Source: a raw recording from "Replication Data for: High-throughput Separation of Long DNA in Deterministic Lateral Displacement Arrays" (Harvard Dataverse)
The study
Purified, dye-stained DNA is pushed by pressure through PDMS pillar arrays designed to sort by size (deterministic lateral displacement; pitch about 18 µm, gaps 2.8 µm, row shift 1/50). DNA length, concentration and flow speed are varied. There are no cells or enzymes; motion is passive transport.

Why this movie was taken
It is one of a set recorded at several pressures and lambda concentrations, with the ladder fixed at 100 µg/mL, to compare the lateral positions of long and short DNA. Here lambda DNA (48.5 kbp) is at 3.7 µg/mL with a 0.25-10 kbp ladder, at 100 mbar (mean gap speed about 760 µm/s), at the array outlet. Sample enters along one side, beside DNA-free buffer. Two unregistered panels show the same region simultaneously: left lambda (YOYO-1), right ladder (YOYO-3); sides and dyes are inferred, bleed-through uncorrected. Flow is right to left (inferred). Pillars are unstained. Widefield, 10x, 1.6 µm/pixel; 220 consecutive frames, 51.7 ms apart (50 ms exposure), 54.28-65.61 s of a 120 s recording; flow start unknown. Moving DNA is blurred and apparent motion may be aliased. Lightly smoothed; contrast fixed separately per panel, gamma 0.7, so panel brightnesses are not comparable.

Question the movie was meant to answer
Where across the outlet do the long and short DNA lie at this flow speed and concentration?

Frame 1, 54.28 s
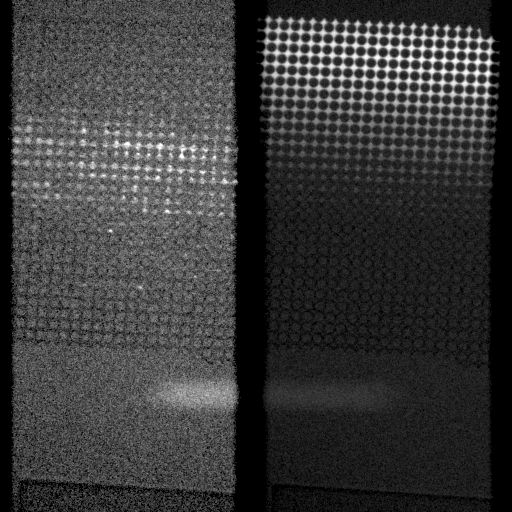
Stained DNA coils are carried by pressure-driven flow through a tilted pillar lattice, with no cells or enzymes acting on them. In such arrays, particles smaller than a critical size zigzag with the stream, while larger ones are bumped sideways one row at a time. Standard estimates put that size near 0.6 µm for this geometry. A relaxed lambda coil (over 1 µm across) should exceed it and most ladder fragments should not, but shear at this speed probably stretches lambda, and crowding by concentrated DNA may alter its path. The outlet position tests whether sorting survives.

Here the two populations are already offset, so sorting was established before the movie began. Ladder DNA fills the gaps beside the sample-side wall and fades over roughly a dozen rows. Lambda concentrates in a band about eight rows wide, over the ladder's fading flank and slightly beyond it into the buffer. Separation is therefore partial, although the faint outermost ladder signal could be lambda bleed-through. Lambda is uneven along its rows, bright in some gaps and weak in others, which suggests the DNA arrives in patches rather than as a uniform stream. A few isolated spots farther into the buffer may be stray molecules, aggregates or stuck material; one frame cannot say.

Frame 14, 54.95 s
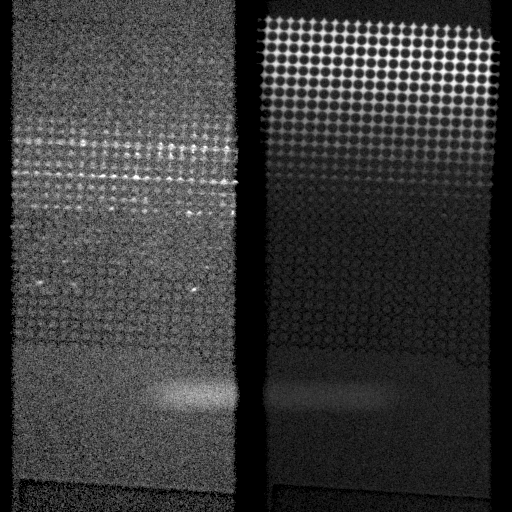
Lambda DNA keeps arriving in patches and most of it stays in its rows, the behaviour expected of molecules being bumped rather than zigzagging. One bright stretch on the sample side of the band drifts downstream and largely leaves the field, while a row nearer the buffer fills from its upstream end until lambda lines it almost continuously. Isolated spots beyond the band also travel parallel to the rows, at very roughly 200 µm/s. That is plausible beside the 760 µm/s gap speed, because flow slows between constrictions. The earlier possibility that these spots are stuck can therefore be dropped for those that moved; they are probably strongly displaced lambda, or aggregates.

At least one fainter spot behaves differently. Between 54.54 and 54.80 s it stops advancing in the space between successive pillars and slips sideways toward the sample side at about 25 µm/s, covering nearly half a row before it is lost. That is how a zigzag step would begin. Upstream, lambda signal also links some neighbouring rows as short cross-flow streaks, which may be such steps superimposed. The main ladder profile is unchanged, so the partial separation holds while lambda supply fluctuates.

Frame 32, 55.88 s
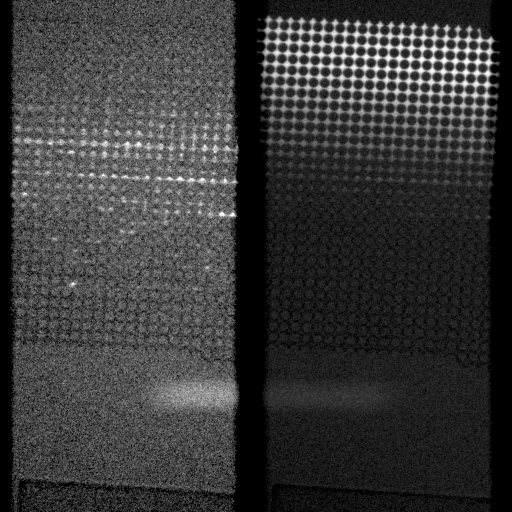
Lambda mostly travels in bumped tracks, but some molecules now begin to leave them. One bright object far into the buffer moves downstream at a nearly constant 210 µm/s, following the row tilt without slipping sideways. A second, nearer the lambda band, enters from upstream at a similar speed, then fades into short streaks and can't be followed with certainty. They are probably large coils or small aggregates. Two fainter spots beyond the band instead slow in the spaces between successive pillars and slip toward the sample side at about 25-35 µm/s, one for 0.3 s from 55.06 s and another from 55.52 s. Each covers a quarter to a third of a row before it is lost, so a finished row change is not seen here.

Within the main band, a lambda-poor stretch travels down the previously continuous row and leaves its downstream end dim, while new bright DNA enters the outer flank. The band keeps its lateral position although supply varies.

Faint ladder-panel spots appear to match that bright outer lambda, favouring bleed-through over displaced ladder, although dye exchange remains possible. The main ladder profile is unchanged.

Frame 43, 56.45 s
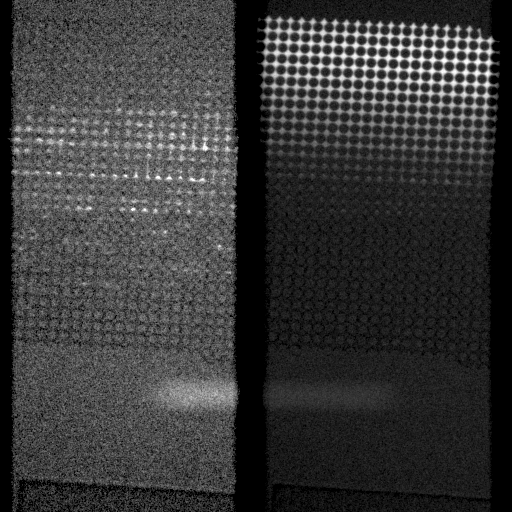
Lambda keeps travelling mainly along rows while its supply fluctuates. The bright DNA entering the outer flank has advanced along a single row at roughly 300-400 µm/s, then separated into two clusters with a dimmer gap between them. It stays in that row, as bumped molecules should. Differing transit times around pillars, or uneven loading upstream, could split it. In the brightest row, lambda refills the dim downstream end while its supply thins at the upstream end by 56.45 s, so another pulse is passing through.

The far outlier leaves downstream in its original track without a visible row change, and another spot enters nearer the band. Between 56.0 and 56.45 s, however, at least four fainter spots in separate pillar columns hold between successive pillars and slip toward the sample side at about 10-30 µm/s, each covering roughly a quarter to a third of a row before it is lost. None drifts the other way, so this is a directed zigzag-like slip rather than random wandering.

Cross-flow streaks again join lambda-rich gaps upstream, one rising from the brightest row toward the sample side, the same direction as those slips. A faint ladder-panel patch moves with the outer lambda, which strengthens the bleed-through reading. The main ladder profile is unchanged, so separation remains partial.

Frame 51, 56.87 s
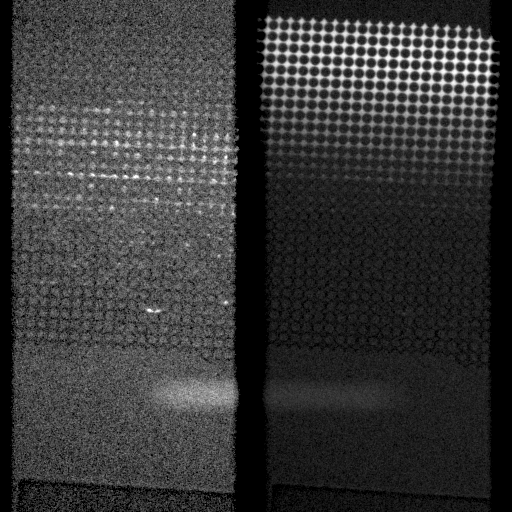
Lambda continues to be carried in bumped rows, and a much brighter object now shows such a track close to the buffer-side edge of the array. It enters from upstream and advances about 360 µm/s, roughly one pillar spacing per exposure, so most of its streak length is probably blur. It follows the row tilt with no visible row change. A bundle of several lambda molecules, or an aggregate, is likelier than one coil given its brightness. A faint ladder-panel counterpart fits bleed-through, though an aggregate could contain both dyes.

The patch in the brightest row moves slower, roughly 200 µm/s, so transit differs between rows or DNA loads. The outer-flank clusters move on and fade while fresh lambda enters the middle rows. Some cross-flow streaks occupy the same inter-pillar spaces for about 0.15 s, consistent with brief holding there or with successive molecules passing. The main ladder profile is unchanged.

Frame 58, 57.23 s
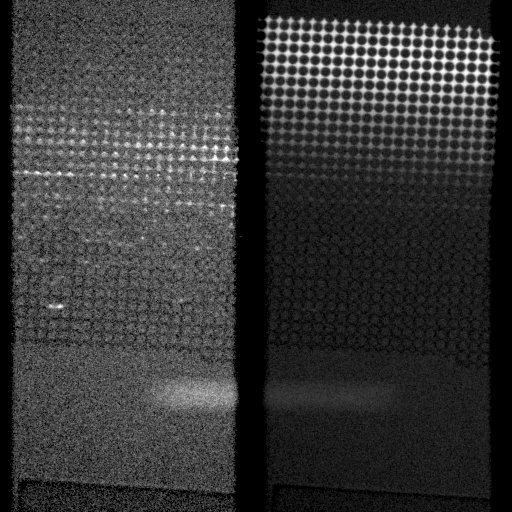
A lambda object now completes a row change. Just buffer-side of the band it enters along one row, stops in the space between successive pillars from about 56.8 s, slips toward the sample side at roughly 25 µm/s, and by 57.23 s is travelling in the next row. That is a zigzag step by DNA displaced well beyond the ladder, so at least some molecules alternate between bumping and zigzagging.

Meanwhile lambda arrives in a broader, denser pulse, and the patch in the brightest row moves downstream at roughly 250-300 µm/s and thins behind. The pulse loads several neighbouring middle rows together, brightest in two of them. Cross-flow streaks link these rows over many upstream columns, and lambda within them drifts the same way as the stepping object. Concentrated lambda forms collective waves in pillar arrays, but those were reported near 400 µg/mL, about four times overlap (PMC10893274); lambda here is far more dilute, so a wave is unlikely.

Near the buffer edge, the bright object speeds up to about 430 µm/s and stays in its tilted track. A dimmer object behind it averages about 190 µm/s and alternates between compact and faint, probably slowing between pillars and speeding through gaps, though exposure timing contributes. The main ladder profile is unchanged, so separation remains partial.

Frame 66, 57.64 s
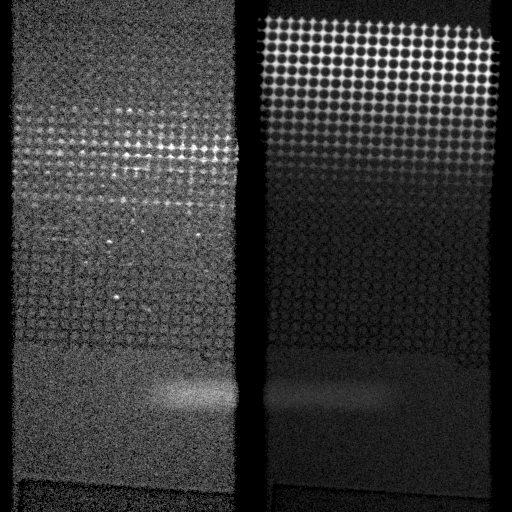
The dense lambda pulse travels downstream mainly along its rows. In the lower of the two brightest middle rows its leading edge advances at roughly 300-340 µm/s and now reaches about mid-field. Meanwhile the older patch, nearer the buffer, drains out and leaves that row's downstream end dim. The outer-flank row carries a thinner, nearly continuous supply. Each row therefore has its own loading history, while the band's lateral position holds.

One cross-flow streak between the two brightest rows recurs in the same inter-pillar column for at least 0.25 s as the pulse moves past. Signal in the upstream columns there shifts from the buffer-side row toward the sample-side one, so some DNA probably steps across while most passes along the rows. Dense signal prevents following single molecules.

The object that had just changed row runs on in its new row at about 340 µm/s. Among the outliers, the bright object exits downstream. The dimmer one behind it speeds up to about 250 µm/s and stays in its tilted track; exposure timing could explain some of its flicker. Other spots travel nearer the band. The main ladder profile is unchanged.

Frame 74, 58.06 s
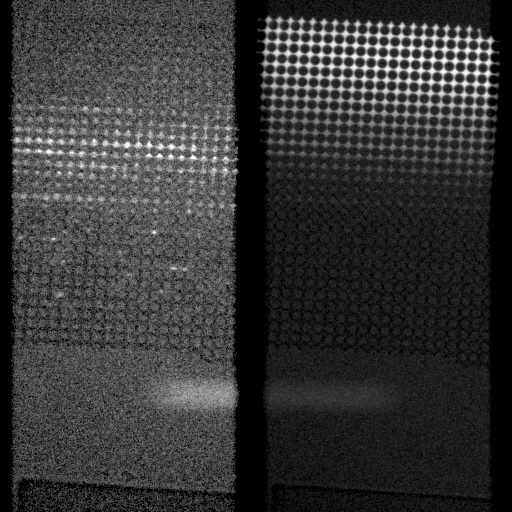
The dense lambda pulse reaches the downstream edge of the view, so DNA now fills the two brightest middle rows along most of their length. Its diffuse front advances at roughly 300-400 µm/s along those rows. A lambda-poor gap follows within the row nearer the buffer, and upstream the sample-side row of the pair thins while the next row buffer-side brightens. That looks like staggered loading, because the sideways drift seen between pillars runs toward the sample side and cannot carry DNA into the buffer-side row. The outer-flank pulse also moves downstream, leaving weaker signal behind it.

Beyond the band, transit speeds differ about threefold. One object appears in the same inter-pillar space in consecutive frames, then one pillar farther on, averaging about 170 µm/s, which suggests brief dwelling between pillars. A newcomer streaks past at about 500 µm/s, probably because it spends less time in slow spaces or follows faster streamlines. Neither visibly changes row. Cross-flow streaks persist upstream where lambda is dense, and the main ladder profile is unchanged, so separation remains partial.

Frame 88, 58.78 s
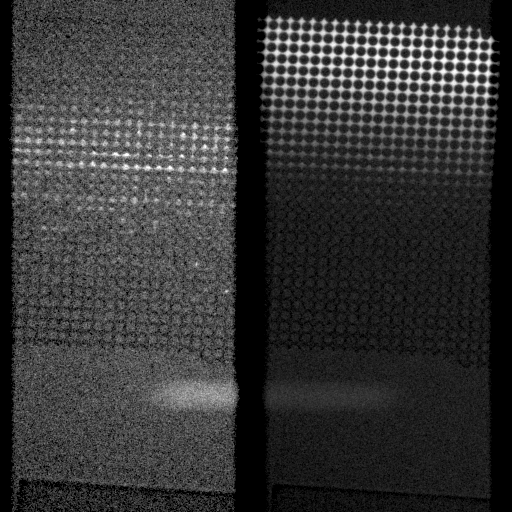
The brightest lambda load now lies one row farther toward the buffer, because the next row fills from upstream while the previously bright pair drains. New DNA appears at that row's upstream end by 58.16 s and lines most of it by 58.78 s. Supply must explain this shift: the load arrives from upstream, and sideways slips between pillars run toward the sample side instead. In the neighbouring sample-side row, DNA forms an elongated streak along the flow, advancing about 400-450 µm/s; stretching or closely spaced molecules, with blur, could produce it.

Diffuse lambda also enters several sample-side rows, with recurring cross-flow streaks. Beyond the band, a compact object stops beside one upstream pillar column from about 58.6 s and begins to slip toward the sample side at roughly 20 µm/s, as a molecule starting a zigzag step would.

Far from the band, the fast object exits after averaging about 570 µm/s. A slower one averages about 250 µm/s and sometimes appears as paired spots in one exposure, as expected if it lingers in two successive spaces and crosses the gap quickly. Both keep their rows. A faint ladder-panel row mirrors the newly loaded lambda row, again favouring bleed-through; separation remains partial.

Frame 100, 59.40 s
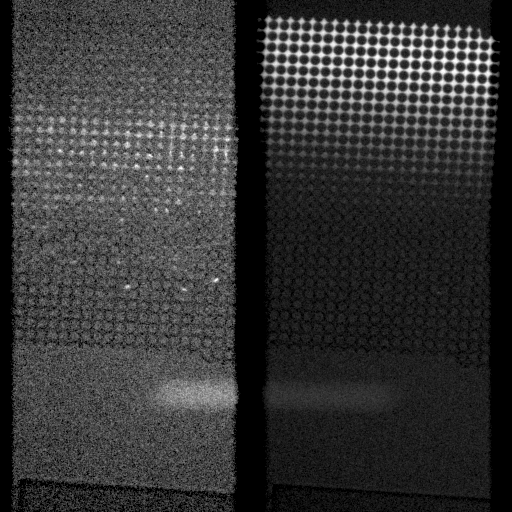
The dense lambda pulse drains downstream along its own row at roughly 400-500 µm/s, leaving weaker DNA behind, while fresh lambda loads rows nearer the sample side from upstream. Uneven supply explains most of this return toward the sample side, although sideways stepping now runs in the same direction and may add to it. The object slipping beside one upstream pillar column is about halfway to the next sample-side row by 59.0 s, after some 0.4 s there, and then moves on. An elongated load on the outer flank passes at about 600 µm/s, then becomes too faint to follow.

By 59.40 s a cross-flow streak in one inter-pillar column spans about 60 µm, several rows. A stained lambda molecule is only about 20 µm long fully stretched, so this probably involves several molecules or concatemers joined by lambda's sticky ends. Blur during one exposure cannot make it, because objects seen slipping sideways move only 1-2 µm in that time. Strong crowding is also unlikely at this lambda concentration, unless DNA is enriched locally.

Far into the buffer, two objects follow the same track at about 260 and 330 µm/s. A third, one row closer to the band, advances more slowly as an oblique streak, probably deflecting around pillars. The main ladder profile is unchanged.

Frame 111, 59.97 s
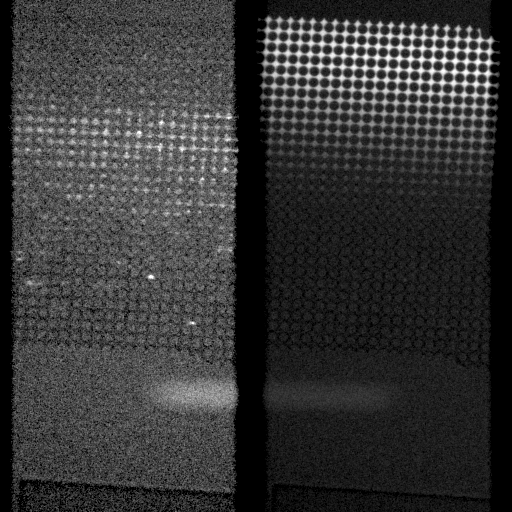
Most lambda and the far outliers stay in their tracks while transit speed varies widely, even among objects sharing one track. Far into the buffer, the trailing member of the earlier pair travels at about 400 µm/s and closes on a leader moving near 280 µm/s, until the two merge into one streak near the downstream edge and can't be told apart. Differences in conformation, depth in the channel or dwelling at pillars could cause this. The third object advances steadily at about 180 µm/s, roughly one pillar every two frames, keeping its row. Another bright object enters close to the array's buffer edge at about 270 µm/s, probably an aggregate.

In the main band, older lambda drains downstream as fresh DNA loads several rows upstream, some in nearly continuous streaks along the flow, consistent with stretched or closely following molecules. The long cross-flow streak breaks up, with shorter ones recurring nearby, so it was no lasting tether. In neighbouring upstream columns on the sample-side shoulder, lambda signal instead creeps toward the sample side at about 20-25 µm/s, as DNA slipping between rows would. The main ladder profile is unchanged, so separation remains partial.

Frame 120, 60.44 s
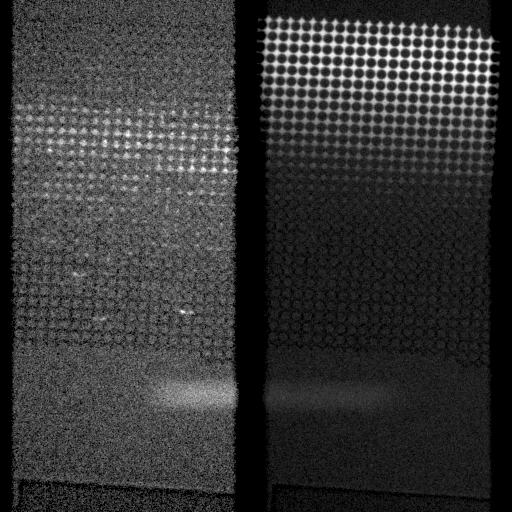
Lambda continues to feed individual rows, and some of it leaks sideways between them. Between about 60.1 and 60.4 s, fresh DNA fills a row on the buffer-side shoulder of the dense band, its front advancing from upstream at roughly 250-300 µm/s to line about a third of the row. The two brighter middle rows stay loaded while their own pulses pass downstream. Most of the new load enters along the row, again favouring staggered supply, but near its front the short cross-flow streaks contain lambda signal that shifts toward the next sample-side row. Beyond the band, a separate spot slips the same way at about 40 µm/s, covering almost half a row between 60.12 and 60.33 s.

The outlier that had been moving at about 180 µm/s speeds up to about 250 µm/s, advancing one pillar in either one or two frames. It repeatedly appears compact at similar points of successive pillar spaces, which supports slow passage there and fast transit through gaps, though exposure timing also contributes. The object nearer the array's buffer edge averages about 310 µm/s. Another enters one row closer to the sample at a similar speed, with paired bright ends. These brighter objects keep their rows. The main ladder profile is unchanged, so separation remains partial.

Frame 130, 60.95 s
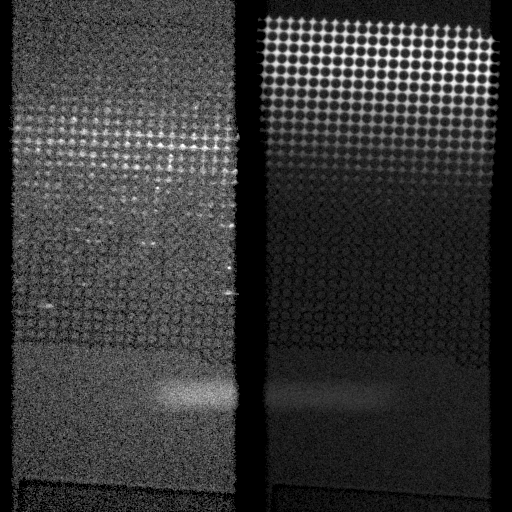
Lambda is again fed row by row, and the heaviest load now lies two rows closer to the sample side. The pulse on the buffer-side shoulder advances at about 260 µm/s and thins behind. Meanwhile DNA first seen at the upstream edge of the sample-side row fills about half of it, almost continuously by 60.95 s. Because each load arrives along its own row, uneven supply still explains most of the shift, although slow sideways slips toward the sample side could contribute. Some cross-flow streaks between these rows change columns within about 0.1 s, so these look like passing encounters rather than a lasting tether.

The object nearest the array's buffer edge leaves downstream at about 340 µm/s. Its neighbour, one row closer to the sample, speeds up from roughly 300 to 430 µm/s without changing track. Speed is therefore not fixed for each object; changing conformation, depth or contact with pillars probably contributes. The older outliers leave downstream, and by 60.95 s several bright ones enter in separate rows, perhaps as one supply burst. The main ladder profile is unchanged, so separation remains partial.

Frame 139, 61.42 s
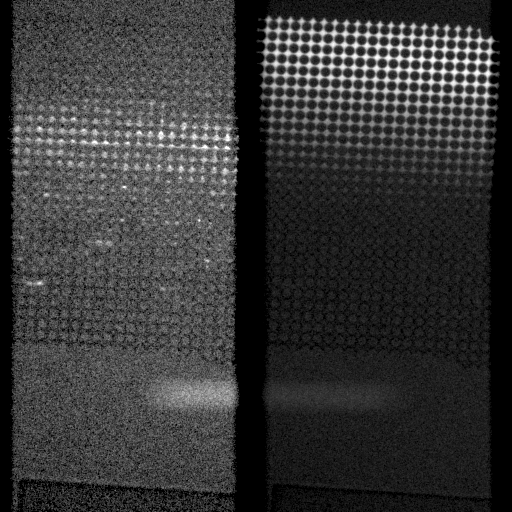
Another lambda object completes a row change just beyond the band. It enters at about 60.9 s, holds beside one upstream pillar column and slips toward the sample side at about 25 µm/s for some 0.35 s, then moves off downstream in the next row by 61.37 s. It is compact throughout and can be followed frame by frame, so successive molecules need not be invoked. This is the slow cross-flow step of a zigzag, taken in the slow space between successive pillars.

In the band, lambda arrives in another broad supply pulse. An older load in the brightest middle row drains downstream at about 330 µm/s, and from about 61.2 s fresh DNA follows it along the same row, with a weaker stretch between them. Neighbouring rows brighten upstream at nearly the same time, pointing to a shared fluctuation in supply. A cross-flow streak recurs in one column for about 0.15 s.

Well into the buffer, two objects in one track differ sharply: the leader travels at about 650 µm/s, close to the gap speed, while the follower averages 250 µm/s. The leader's blur length fits its speed, arguing against aliasing. One row-keeping outlier manages only about 150 µm/s. The main ladder profile is unchanged; separation remains partial.

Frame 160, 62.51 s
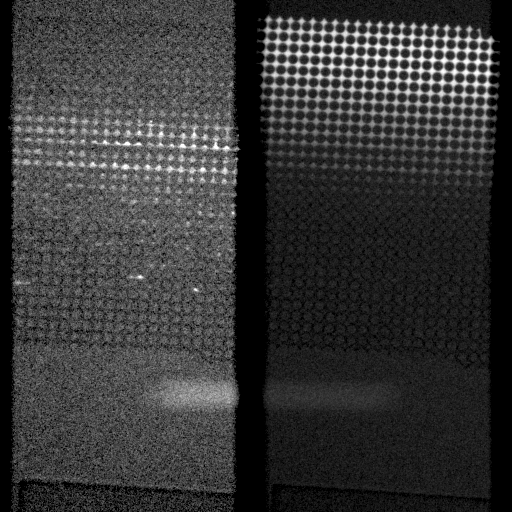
Lambda DNA shows two dense loads flanking a weaker row that drains downstream. In the sample-side row, a new pulse enters around 61.9 s and advances at roughly 300 µm/s, becoming an elongated streak with weaker DNA behind. Two rows toward the buffer, DNA fills from upstream and lines most of the row by 62.51 s. Exchange between these rows must be slow or brief compared with transport along them, but it is not absent: cross-flow streaks reach into the weak row upstream. The ladder panel faintly mirrors the buffer-side load, again favouring bleed-through.

Beyond the band, sideways steps recur. At about 61.6 s a spot holds beside an upstream column and slips toward the sample side at about 35 µm/s, probably completing its change of row by 62.0 s. Another starts the same slip at about 62.4 s, one row closer to the band.

Farther into the buffer, one object travels at about 500 µm/s, while another enters the same track at about 225 µm/s. A third, one row closer to the sample, travels at about 400 µm/s. These brighter objects keep their rows, so transit speed probably depends on conformation, depth or pillar contact more than on track. Other outliers thin as the recent burst passes. The main ladder profile is unchanged; separation remains partial.

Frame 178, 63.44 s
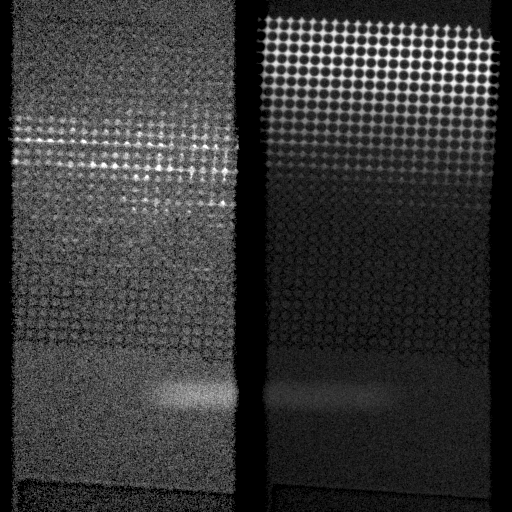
Lambda's two dense rows drain downstream while its supply broadens. The sample-side load advances at roughly 300-400 µm/s to the downstream edge, leaving a weaker, patchier upstream end. A pulse in the buffer-side row moves at a similar speed. From about 62.7 s, lambda also enters from upstream about three rows farther into the buffer, and by 63.44 s it occupies nearly half of that outer flank. A faint ladder-panel counterpart again favours bleed-through.

Cross-flow streaks multiply upstream, and by 63.44 s several bridge the weak row between the dense ones, so that row is no barrier. Beyond the band, one object holds beside a pillar column from about 62.9 s and slips toward the sample side for some 0.4 s at about 20 µm/s, reaching nearly half a row before it is lost.

Farther into the buffer, one object exits at about 460 µm/s, while another, one row farther from the sample, speeds up from roughly 230 to 360 µm/s in its own track, so speed again changes within one object's passage. Few bright outliers then remain. The main ladder profile is unchanged; separation remains partial.

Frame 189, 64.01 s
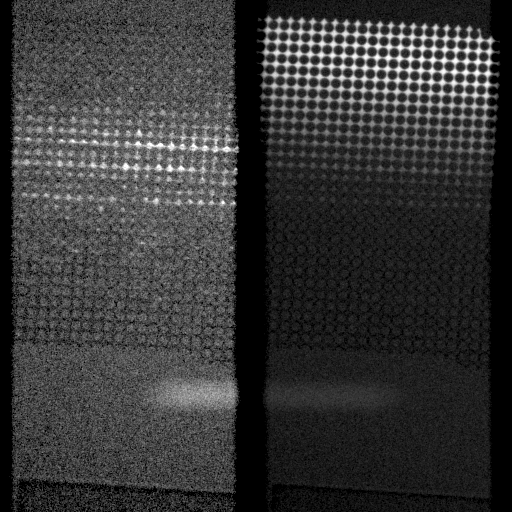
Lambda's two dense rows reload almost together from upstream while staying in place, the strongest sign yet of a supply pulse shared across rows. Both fronts advance at about 200-250 µm/s, slower than the older load ahead of the buffer-side one, which drains at roughly 400 µm/s. Slower transit could reflect longer dwelling at pillars. By 64.01 s the buffer-side pulse is already thinning upstream. In the outer flank, DNA travels at about 280 µm/s nearly to the downstream edge, and a second load follows after a weaker gap; no sideways arrival from the dense band is evident.

The row between the dense loads stays comparatively weak despite persistent cross-flow streaks. Exchange into it is therefore limited, or DNA stepping in from the buffer side also steps out again toward the sample side.

One outlier travels at about 230 µm/s, while another, if correctly matched, travels near 600 µm/s; neither visibly changes row. The main ladder profile is unchanged, so separation remains partial.

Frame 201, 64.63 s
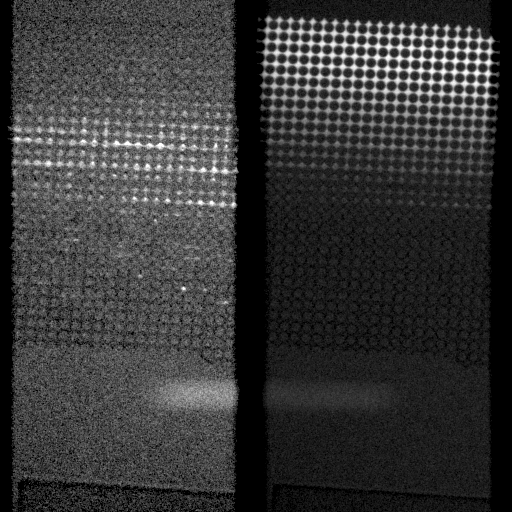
Lambda supply now diverges between rows: the outer flank and the buffer-side dense row reload together from upstream from about 64.5 s, while the sample-side row thins at its upstream end. The earlier shared pulse was therefore temporary, or each pulse reaches only some rows. The last bright load in the sample-side row travels at about 350-400 µm/s as an elongated streak. An older load in the buffer-side row drains at a similar speed. By 64.63 s a few cross-flow streaks span the weak row between them, and some lambda signal in the upstream columns moves off the buffer-side row toward it.

Beyond the band, two compact objects in well-separated rows travel at nearly the same 150-170 µm/s, about one pillar every two frames, without changing row. Their compactness at matching points of successive pillar spaces fits slow passage there; large coils or small aggregates remain likely. Faint ladder-panel counterparts mirror the new lambda loads, consistent with bleed-through. The main ladder profile is unchanged, so separation remains partial.

